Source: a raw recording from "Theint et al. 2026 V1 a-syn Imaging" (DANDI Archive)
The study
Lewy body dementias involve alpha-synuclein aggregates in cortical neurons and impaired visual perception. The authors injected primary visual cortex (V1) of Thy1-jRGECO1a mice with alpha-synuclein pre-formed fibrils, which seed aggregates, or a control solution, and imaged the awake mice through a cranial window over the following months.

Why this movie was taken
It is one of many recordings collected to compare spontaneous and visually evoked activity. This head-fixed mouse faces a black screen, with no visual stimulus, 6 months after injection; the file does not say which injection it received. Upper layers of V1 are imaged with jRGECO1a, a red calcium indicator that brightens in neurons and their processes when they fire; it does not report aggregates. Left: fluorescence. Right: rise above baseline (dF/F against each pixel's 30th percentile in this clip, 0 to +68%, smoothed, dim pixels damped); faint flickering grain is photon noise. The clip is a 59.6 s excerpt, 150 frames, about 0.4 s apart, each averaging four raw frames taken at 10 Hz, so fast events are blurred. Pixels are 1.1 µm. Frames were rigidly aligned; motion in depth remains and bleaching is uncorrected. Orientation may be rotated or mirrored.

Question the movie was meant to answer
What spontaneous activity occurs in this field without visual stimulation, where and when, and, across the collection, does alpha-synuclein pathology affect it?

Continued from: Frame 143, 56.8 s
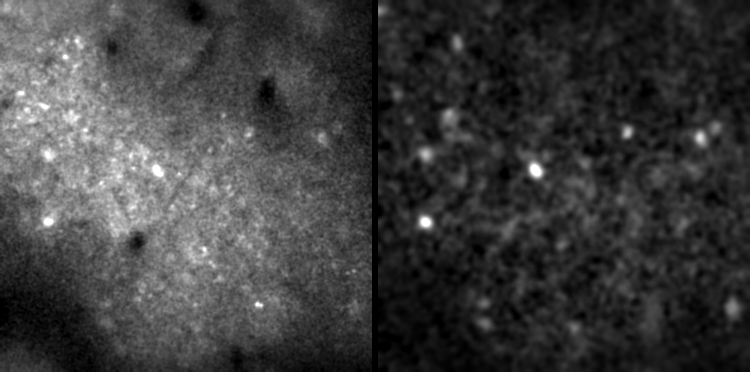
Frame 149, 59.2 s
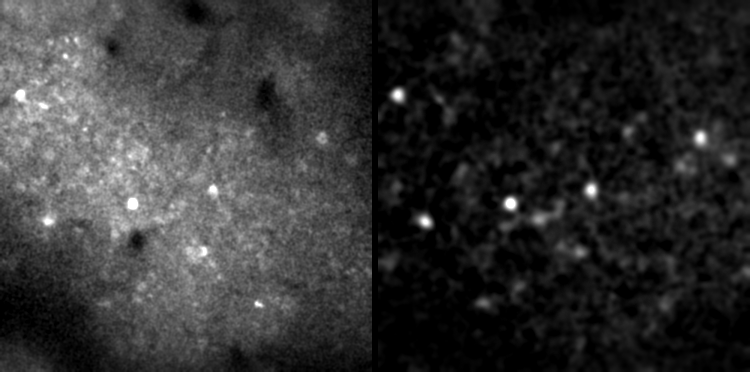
The network moves into its densest sustained bout: about 10 to 13 profiles are raised at once from 57.6 to 58.4 s and eight or nine at 58.8 to 59.2 s, against one to three in the quiet stretch around 40 s. The central profile that jumped at 56.8 s stays strong at 57.2 s although the haze falls, then declines unevenly and is lost by 59.2 s. That favours a real burst over the depth shift I raised earlier. Its central neighbour about 65 µm away peaks at 57.6 s, dips, then peaks higher at 58.8 to 59.2 s, so renewed spiking is likely. These two were also active together at 8.4 and 18.0 to 19.2 s, which suggests shared input.

Near the dim margin, the lower neighbour stays raised throughout, while the upper one peaks at 58.0 s and is lost by 58.8 s, confirming their loose coupling. An upper-flank element and the cell beyond the large upper vessel also strengthen at 58.0 s, perhaps through shared, arousal-related drive. The tissue structure shifts during this bout, so depth motion may add to it, but most active profiles sit where cells fired earlier.

At 59.2 s a profile beside the lower vessel appears abruptly, in the place of the cell that fired at 18.8 s, so firing is the better reading. One at the upper flank's edge builds over two frames. Whether alpha-synuclein shapes this pattern cannot be judged from this clip alone.

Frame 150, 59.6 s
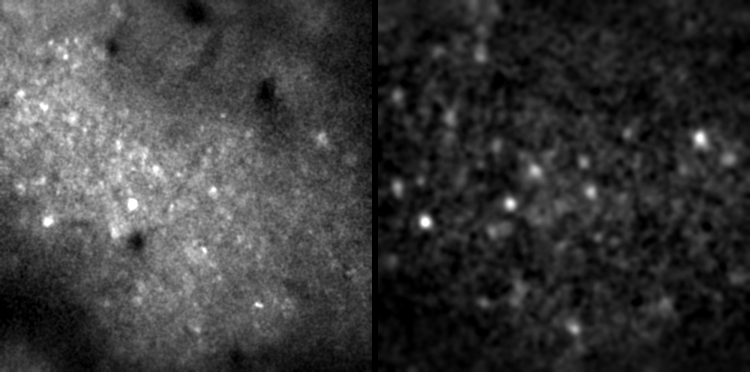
The clip ends with the dense bout still in progress: the most recently active neurons are losing calcium at different rates, while others hold or gain signal, and about nine profiles remain raised. The profile that appeared beside the lower vessel at 59.2 s weakens but stays clearly raised in the same place, and the central neuron that appeared to burst twice drops further. The upper-flank-edge profile loses more than half its signal in one frame. All three fit calcium clearance after a spike burst, since a loss of about half per frame is typical of this fast indicator.

The lower neighbour near the dim margin and the cell beyond the large upper vessel stay strongly raised, so continuing spikes are plausible there. The central profile that fired from 56.8 s is moderately raised again, and one near the lower margin joins it, with slight haze. A thin dark line, probably a vessel, emerges as flank puncta sharpen and the paired ring dims, so a depth shift may explain some of these gains and losses. The lower-vessel profile persists through that change, making real firing at 59.2 s more likely.

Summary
In awake visual cortex, recurrent, thalamic and arousal-related inputs drive pyramidal neurons to spike. Each burst admits calcium, which jRGECO1a reports until pumps and buffers clear it. With a half-decay of 110 to 180 ms in Thy1-jRGECO1a visual cortex [PMC6181368], a burst can be largely over within a 0.4 s frame or two. Here most neurons stayed quiet while scattered profiles, mostly 9 to 15 µm across and so probably cell bodies, fired again and again in the same places.

Overall activity waxed and waned. A few cells fired from 0.4 s. One central cell dominated the first 17 s, bursting at 4.0, 5.2, 9.6 and 13.2 s among others. Staggered bouts followed at 17.6 to 19.6 s and 26.4 to 28.4 s. From about 34 to 46 s the field was nearly silent, with one to three profiles active at a time. A population episode at 47.2 to 48.0 s raised 11 to 15 together, and the densest sustained bout ran from about 56 s to the end.

No travelling wave or field-wide burst appeared. Haze rose and fell by several per cent across the whole frame, including the dim margin outside the labelled tissue, so it cannot be read simply as neuropil calcium. Depth motion probably contributed at 24.4, 32.8 and after 56.8 s, when fine structure also changed, but not clearly at 51.2 s. Frame-wide swings of similar size occur in two other mice.

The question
The movie answers the question partly. Without visual stimulation, this field shows sparse, mostly asynchronous firing for most of the minute, scattered across the labelled tissue, with a long quiet stretch and two episodes (47.2 to 48.0 s and 57.6 to 58.4 s) in which more cells overlap than independent firing would usually give. The excess is modest, and onsets within single frames are no more aligned than chance. The near-synchrony at 16.4 s involves only about five profiles and is within chance. The best-supported firing is in cells whose resting outline persists or that return in the same place: the two rings below the centre (12.8, 20.8, 23.6, 30.4, 44.0 and 55.6 s), the upper ring (28.4, 29.6 and 30.8 s) and the central cells. Depth motion, display saturation and slow frames leave exact cell counts, amplitudes and spike timing uncertain. Pupil and running are not available, so arousal is a guess.

The movie cannot show whether alpha-synuclein affects this activity: the injection is unknown, aggregates are unlabelled, and no known control is available for comparison. That needs the whole collection.

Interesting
First, individual cells have distinct firing styles. The central cell bursts and clears repeatedly in the first 17 s, then only at 26.4 and 32.8 s with weaker activity later, while the cell beyond the large upper vessel holds raised calcium for more than six seconds from 47.2 s. I am fairly sure of the recurrence. Longer volumetric imaging with a calcium-insensitive marker would confirm identity.

Second, being close does not predict firing together. The two touching rings never burst together (r = -0.13), and the two main dim-margin neighbours are only weakly related (r = 0.19, within chance). Yet two central cells 65 µm apart rise together at 8.4, 18.0 to 19.2 and 57.6 to 58.4 s (r = 0.64, beyond time-shifted controls). They may share input. My confidence is moderate, from one minute of data and after choosing the pairs by eye. Longer recordings with pupil and locomotion would test it.

Third, the bright lower punctum persists from 0.0 to 59.6 s with almost no calcium rise. It could be lysosomal indicator, which is known for jRGECO1a [PMC4846379], or autofluorescent lipofuscin; its appearance does not identify an aggregate. I am confident it persists, unsure what it is. Spectral imaging, then staining the same site for LAMP1 and phosphorylated alpha-synuclein, would help.

